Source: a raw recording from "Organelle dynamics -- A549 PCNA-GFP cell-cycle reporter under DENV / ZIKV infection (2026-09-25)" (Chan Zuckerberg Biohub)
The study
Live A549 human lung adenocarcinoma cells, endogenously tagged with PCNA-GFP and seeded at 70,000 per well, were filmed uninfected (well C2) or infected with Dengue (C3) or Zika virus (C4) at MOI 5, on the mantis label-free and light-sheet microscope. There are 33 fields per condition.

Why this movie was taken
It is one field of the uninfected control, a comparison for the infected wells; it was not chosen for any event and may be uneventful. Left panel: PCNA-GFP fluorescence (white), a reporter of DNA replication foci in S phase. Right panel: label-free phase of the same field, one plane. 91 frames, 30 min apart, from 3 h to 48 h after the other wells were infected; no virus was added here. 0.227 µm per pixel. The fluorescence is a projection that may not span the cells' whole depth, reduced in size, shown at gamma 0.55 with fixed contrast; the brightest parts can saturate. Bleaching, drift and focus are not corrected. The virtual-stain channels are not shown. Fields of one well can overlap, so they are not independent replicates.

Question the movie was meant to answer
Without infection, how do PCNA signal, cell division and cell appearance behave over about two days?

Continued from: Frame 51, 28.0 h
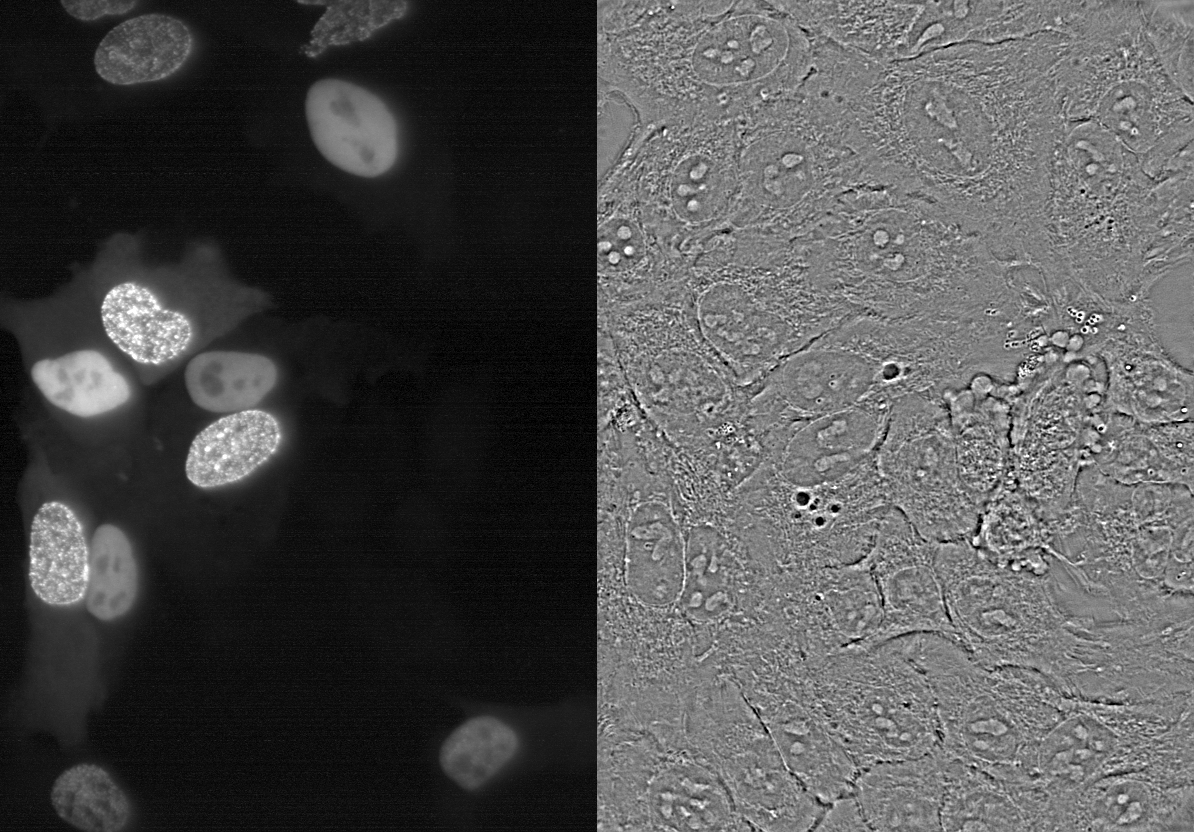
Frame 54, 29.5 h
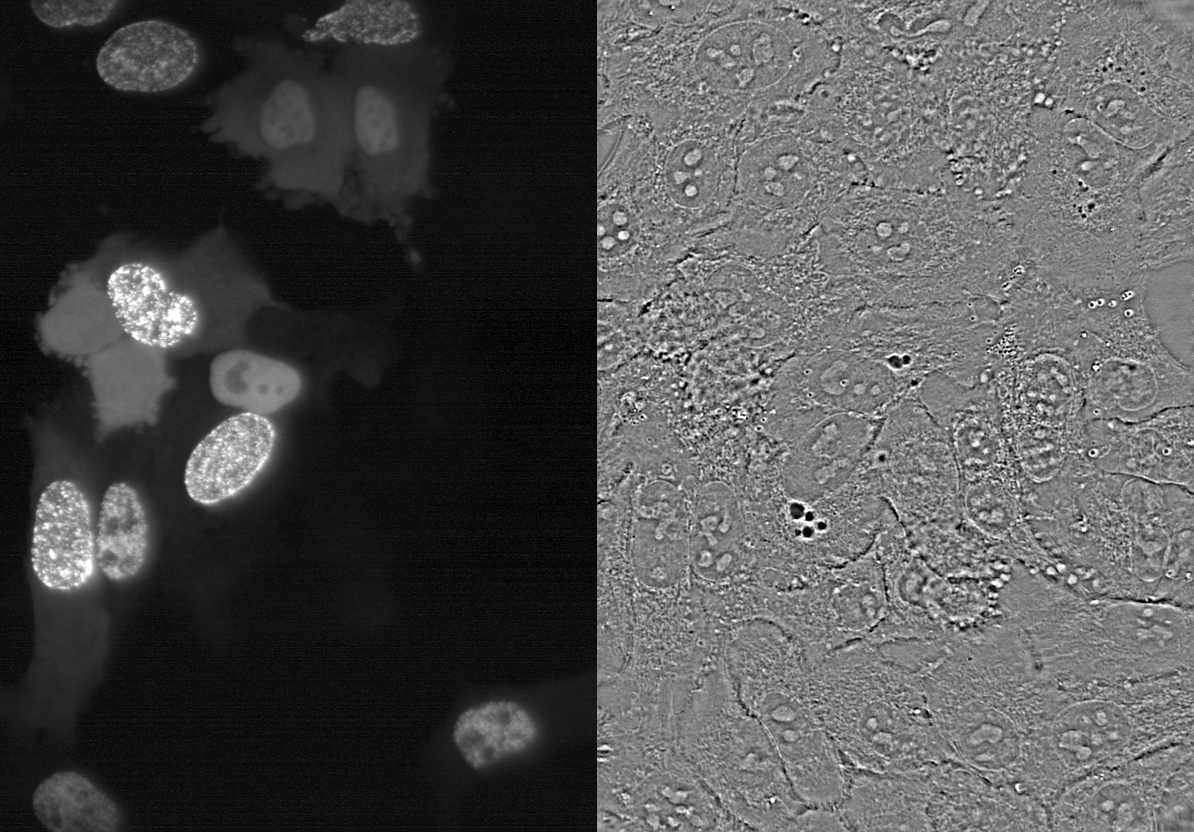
Both cells that finished replication by 27.5 h now divide, confirming that their smooth nuclei were in G2. The upper nucleus loses its boundary and PCNA floods the flat cell at 28.5 h. Cytokinesis follows at 29.0 h, and two PCNA-enriched nuclei have re-formed by 29.5 h, so envelope breakdown to re-import took roughly 1 to 1.5 h after a G2 of about 3 h. In the leftmost cell the dark nucleoli disappear at 28.5 h, as in prophase. It is round at 29.0 h and in cytokinesis at 29.5 h, after a G2 nearer 1.5 h and 24 h after its own birth at 5.5 h, a full cycle.

The two sisters born at 21.5 h enter S phase together: the smooth member of the lower-left pair and the daughter that migrated away to the right both gain foci at 28.5 h. Their G1 of about 7 h stays matched though they no longer touch. The lobed nucleus condenses its foci into bright clusters about 13 h after entry, consistent with late S.

The three unlabelled masses flatten into cells with an elongated, multilobed nucleus and smaller ones, consistent with abnormal segregation. An unlabelled neighbour rounds up at 29.0 h and has split by 29.5 h.

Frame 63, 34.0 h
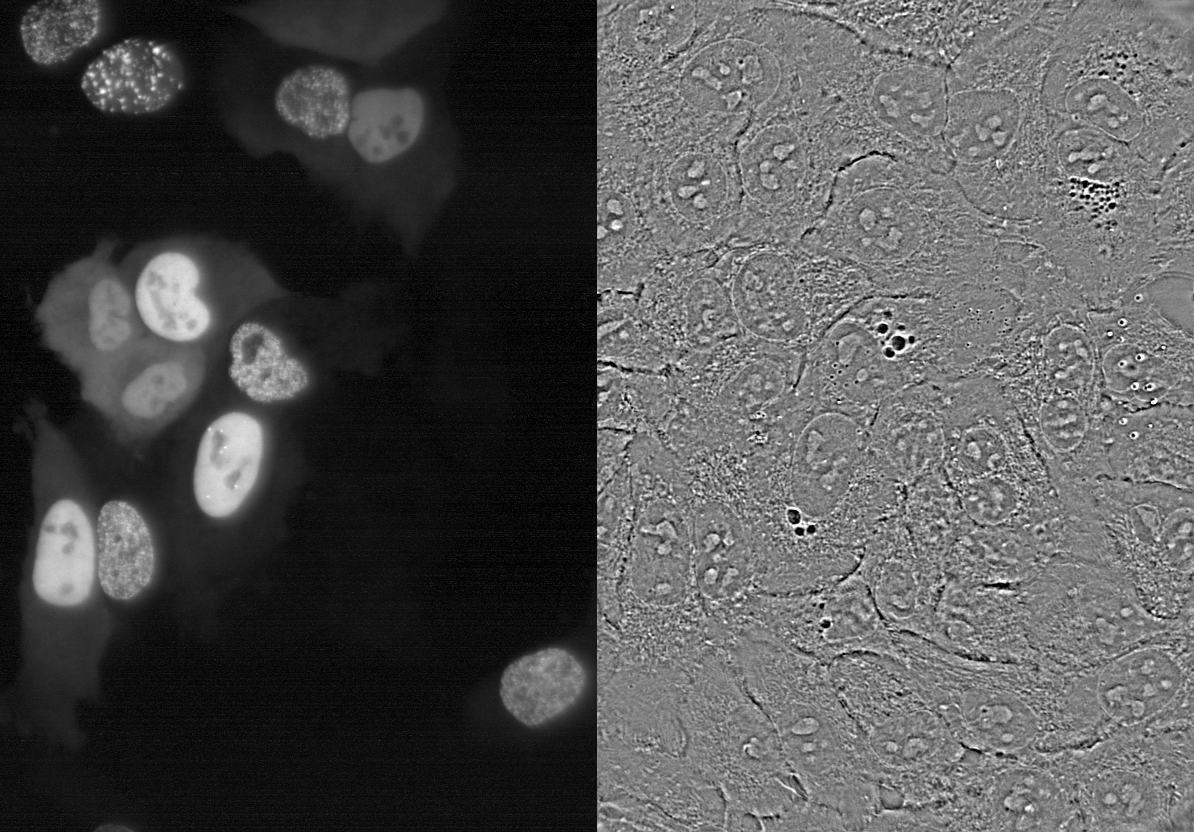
Four labelled cells complete or nearly complete replication, each by the same late-S sequence. The lower-left nucleus and the lobed left nucleus condense PCNA into coarse foci by 31.0–31.5 h, keep a few at 32.0 h and are essentially smooth at 32.5 h, about 15 and 16 h after entry. The central S-phase nucleus follows, with large foci at 33.0 h and only a few spots at 34.0 h, about 15 h after entry. The upper-edge nucleus, the one with the bud, is smooth by 32.5 h; at 34.0 h PCNA fills that flat cell with no nucleus in view, probably envelope breakdown after a G2 of about 1.5 h. Its likely sister is still in late S.

The long-smooth central nucleus gains foci between 31.0 and 31.5 h. It belongs to one of the two small daughters seen re-importing PCNA at 3.0 h, so its G1 lasted about 28 h against about 15 h in its sister, the lower-left cell. It was in a prolonged G1 or reversible quiescence, not permanent arrest; its nuclear PCNA fell by about 30% before entry, as endogenous PCNA does when some other cell types leave the cycle [PMC5464964].

One upper daughter from 29.0 h has foci by 33.5–34.0 h, a G1 of only about 5 h, while its sister stays smooth. The left daughters from 29.5 h rebuild PCNA-enriched nuclei by 31.0 h and remain G1-like.

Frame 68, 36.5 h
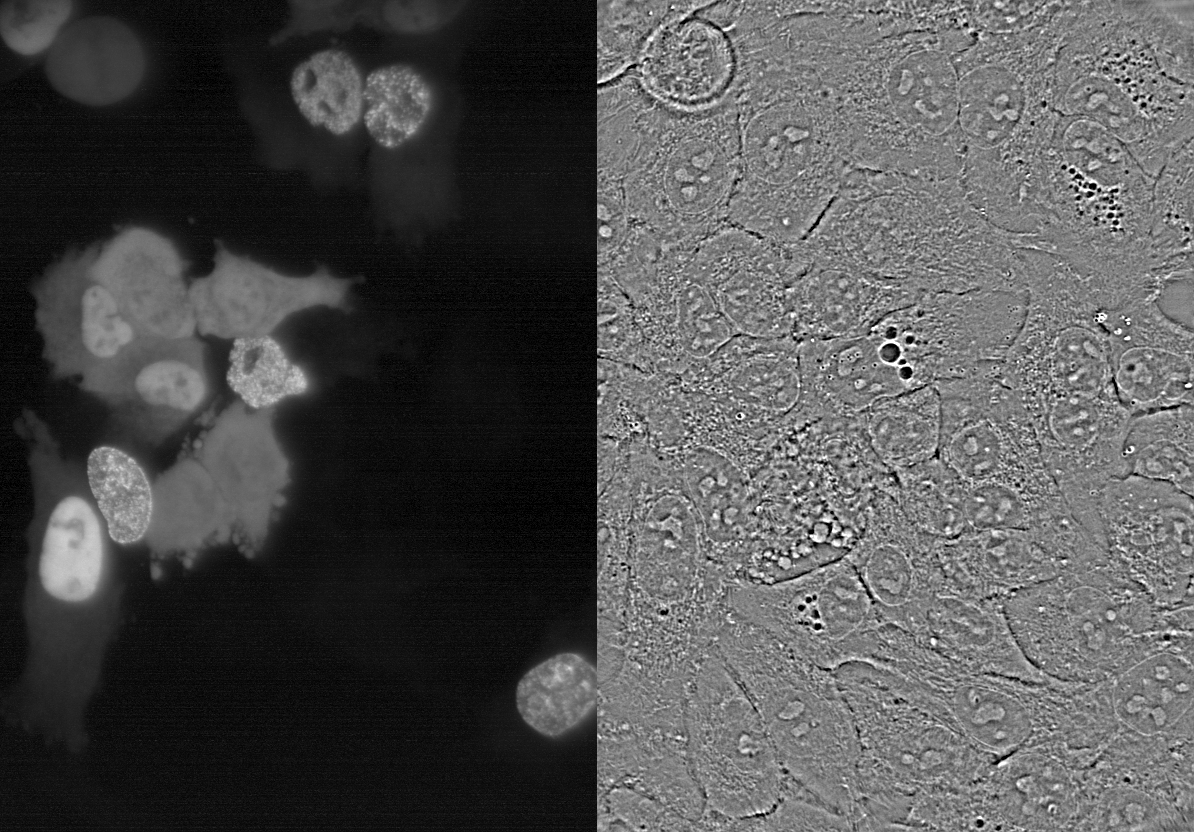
Three labelled cells complete cytokinesis and a fourth enters mitosis, so division continues briskly without virus. The upper-edge cell rounds up at 34.5 h and splits by 35.0 h, confirming envelope breakdown at 34.0 h. The lobed left cell loses its nucleoli at 34.5 h, as in prophase, and is two blebbing lobes at 35.0 h. Its daughters flatten by 35.5 h, but PCNA is still barely nuclear at 36.5 h, so re-import is slower than in the upper cell at 29.5 h.

The central cell keeps tiny PCNA spots at 34.5 h and floods with PCNA at 35.5 h, then rounds up and divides by 36.5 h. G2 was therefore about 1 h or less, unless those last spots were residual clamps. The lower-left cell has stayed in G2 for about 4 h.

The late-S upper nucleus turns smooth at 34.5 h and that cell rounds up by 36.5 h. Its neighbour finishes replication by 36.0 h.

The second upper daughter from 29.0 h enters S phase at 36.5 h, about 2.5 h after its sister.

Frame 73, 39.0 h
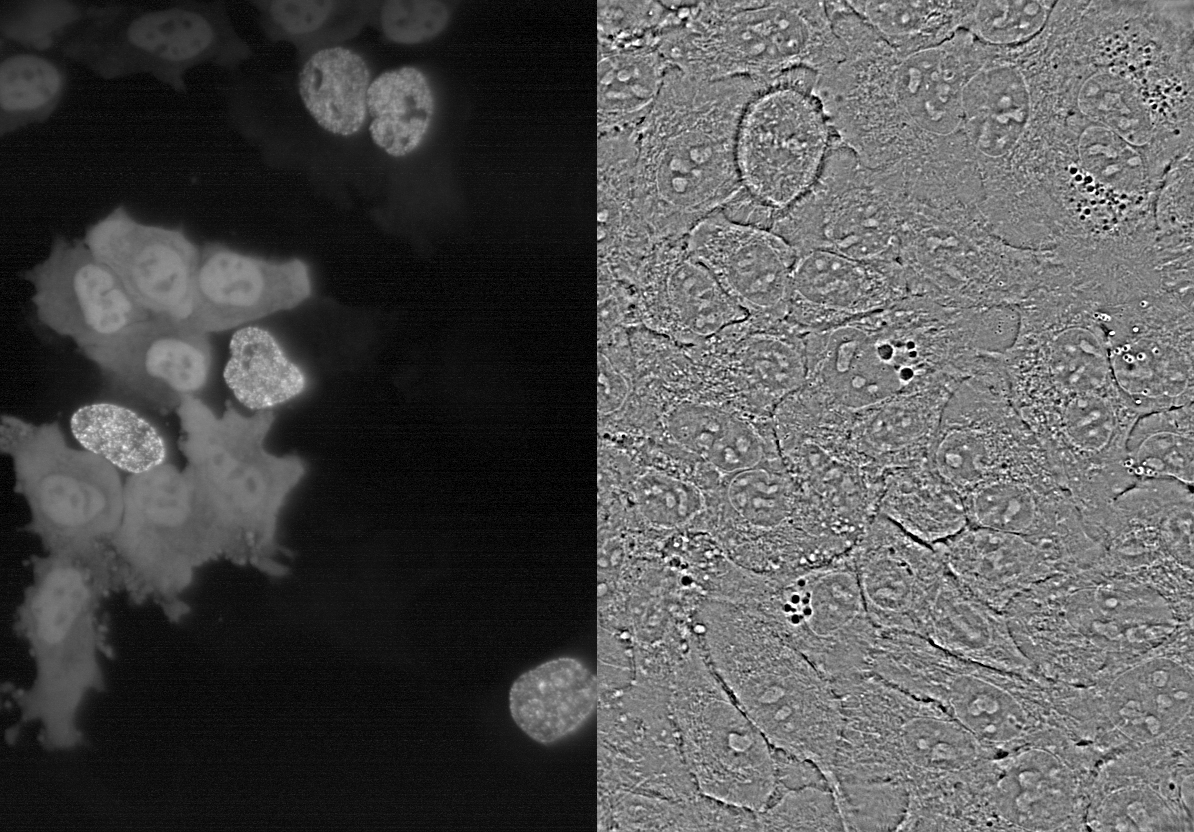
The lower-left G2 cell finally divides. PCNA leaves its bright, smooth nucleus and floods the whole cell at 37.0 h, showing envelope breakdown after a G2 of roughly 4.5 h, the longest seen here. The cell shortens by 37.5 h, leaving a beaded tail behind, and separates into two blebbing daughters by 38.0 h, about 35 h after its own birth. PCNA is only weakly nuclear in them at 39.0 h.

The upper-left round cell has divided by 37.0 h, and its daughters already have PCNA-enriched nuclei by 37.5 h. Its neighbour, smooth since 36.0 h, floods with PCNA at 38.5 h, so it too enters mitosis after a G2 of about 2.5 h. The daughters from 35.0 h recover more slowly: their nuclei rise to about 1.7 times the cytoplasmic level only by 38.0 h, about 3 h after cytokinesis, supporting slow re-import in some lineages. The 36.5 h daughters flatten with faintly enriched nuclei.

Both left-hand daughters from 29.5 h remain smooth, so their G1 exceeds 9 h. The upper pair, the central nucleus, the oval left nucleus and the right-edge nucleus all keep foci, as replication continues.

Cells without detectable PCNA-GFP also cycle: one retracts at 37.0 h and is two cells by 37.5 h, and another has rounded up at 39.0 h.

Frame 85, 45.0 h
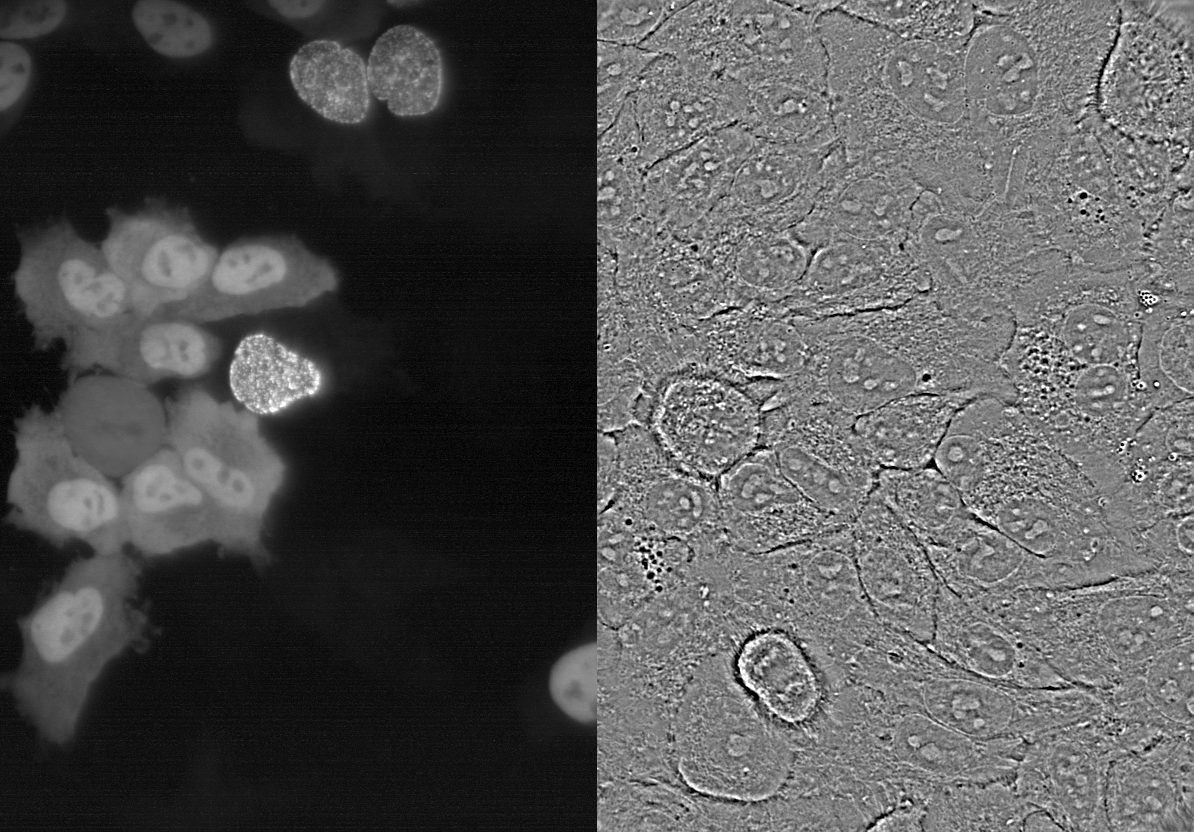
The oval left nucleus completes replication and the cell enters mitosis. Its fine PCNA pattern condenses into large bright foci by 41.0 h, leaves only tiny spots at 42.0 h and is smooth by 43.0 h. At 45.0 h the cell is round and PCNA is dispersed throughout it, with a faint darker band that is probably aligned chromosomes excluding the clamp. G2 lasted roughly 2–3 h. Its sister at the right edge also finishes S phase, coarse until 42.5 h, reduced to tiny spots at 43.0 h and smooth by 43.5 h, about 14.5 h after entry, but has not divided.

The central nucleus gains a bright PCNA rim and coarser foci about 13–14 h after entry, consistent with late S, while the upper pair is still replicating. One upper-edge daughter from 35.0 h gains foci at 43.5–44.0 h, a G1 of nearly 9 h.

The left-hand daughters from 29.5 h remain smooth, so their G1 exceeds 15 h, against 4–11 h in most lineages, though the central cell of the same group took about 28 h and then replicated. Their nuclear PCNA has not fallen, so nothing here marks them as having left the cycle. The 38.0 h daughters slowly regain nuclear PCNA over several hours.

An unlabelled lower cell rounds up by 45.0 h with two separated chromatin bands, as in anaphase.

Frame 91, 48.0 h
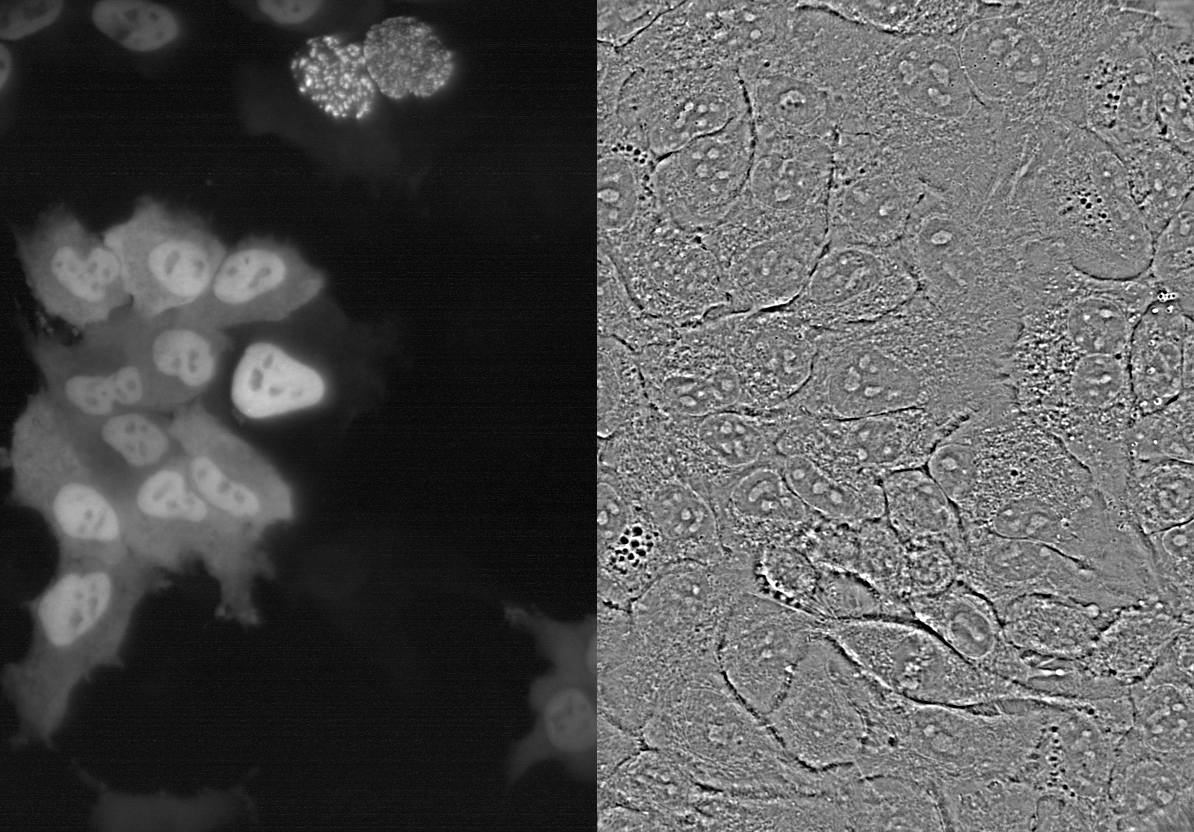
Division and replication continue to the last frame, even in a nearly confluent sheet. The round left cell completes mitosis: it splits by 45.5 h, and both daughters have PCNA-enriched nuclei by 46.0 h, much faster re-import than the roughly 3 h seen in some lineages. Its sister at the right edge floods with PCNA at 46.0 h and is in blebbing cytokinesis by 46.5 h, after a G2 of about 3 h. Both were born at 21.5 h, so these two complete cycles took 24 and 25 h, closely matched from S-phase entry to division.

The central nucleus finishes S phase abruptly: large foci persist to 47.0 h, only peripheral spots remain at 47.5 h, and PCNA is diffuse by 48.0 h, about 16.5 h after entry. In the upper pair, one nucleus gathers PCNA into coarse late-S foci, while its sister stays finer, consistent with their staggered entry.

The left-hand daughters from 29.5 h remain smooth, a G1-like state exceeding 18 h; prolonged G1 and quiescence cannot be told apart here, and their steady nuclear PCNA gives no positive sign of exit. Several unlabelled cells also round up, and some divide. Without virus, cycling persists but its timing varies widely.

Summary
PCNA loads onto replicating DNA, so its pattern follows the cell cycle in these unsynchronised A549 cells. In G1 the nuclei are smooth. In S phase they fill with many foci, which finally merge into fewer, larger ones before dispersing (25.5, 48.0 h). Smooth G2 nuclei follow, then PCNA floods the cell at envelope breakdown and the cell divides.

Early on, cells replicated and divided while spreading into gaps. Labelled cells divided at 5.5, 10.5 and about 12 h, S-phase entries followed from 11.5 h, then divisions at 20–21.5 h, another wave at 29–39 h, and two more at 45.5–46.5 h. Where both ends were seen, S phase lasted about 13.5–16.5 h (ten nuclei), roughly twice the 7 h reported in HeLa [PMC3447815], and G2 about 1–4.5 h. G1 varied most, from about 4 to 28 h. Whole cycles, division to division, took 24–30 h in most traced cells and about 35 h in one. By 48.0 h the sheet was nearly confluent. The upper pair was still replicating, while the labelled left group was smooth. Cells without detectable PCNA-GFP also divided throughout.

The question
The movie answers partly. It shows clearly that, without virus, PCNA cycles through ordered patterns, cells keep dividing, and the sheet fills in without widespread death. Foci at 14.5 and 28.0 h, post-mitotic cells with PCNA throughout at 36.5 h, and late-S foci beside smooth nuclei at 48.0 h support this. Vesicle-rich, rounded, blebbing or abnormal cells also occur here, so those features alone do not indicate infection, and nor does a nucleus that stays smooth for a day.

It cannot give population rates: only some cells report PCNA, cells leave the field, and lineages are few and partly inferred. G1, G2 and quiescence look alike except by sequence. Signal level also varies between cells and is uncorrected.

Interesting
1. G1 length is very uneven. The sisters already born at 3.0 h entered S after about 15 and 28 h, and the 29.5 h daughters were still smooth at 48.0 h, while other cells took 4–11 h and the 21.5 h sisters entered together at 7 h. Another uninfected field of this well also has a pair that waited about 18 and 26 h, then replicated, so a long pause is often reversible. Inherited signals, crowding, damage or light stress could set it. The spread is fairly certain, its cause is not. Test with a CDK2 sensor, p21 and YAP staining, different seeding densities and reduced illumination.

2. Nuclear PCNA recovered within about 1 h of division in some cells but took about 3 h or more in others, and cytoplasmic signal persisted at 48.0 h. Slow import, high expression or cell thickness could explain it. I am moderately sure of the difference. Test with an NLS-reporter, lamin label, photobleaching and 3D imaging.

3. One apparently binucleate, barely labelled cell formed three masses at 28.0 h, then cells with irregular nuclei. Also, a daughter with a budded nucleus (14.5 h) entered S at 19.0 h, its bud gaining foci too, and probably the same cell divided in two at 35.0 h. Segregation errors may not block cycling. Confidence is low to moderate. Test with live DNA, centrosome and p53 markers.

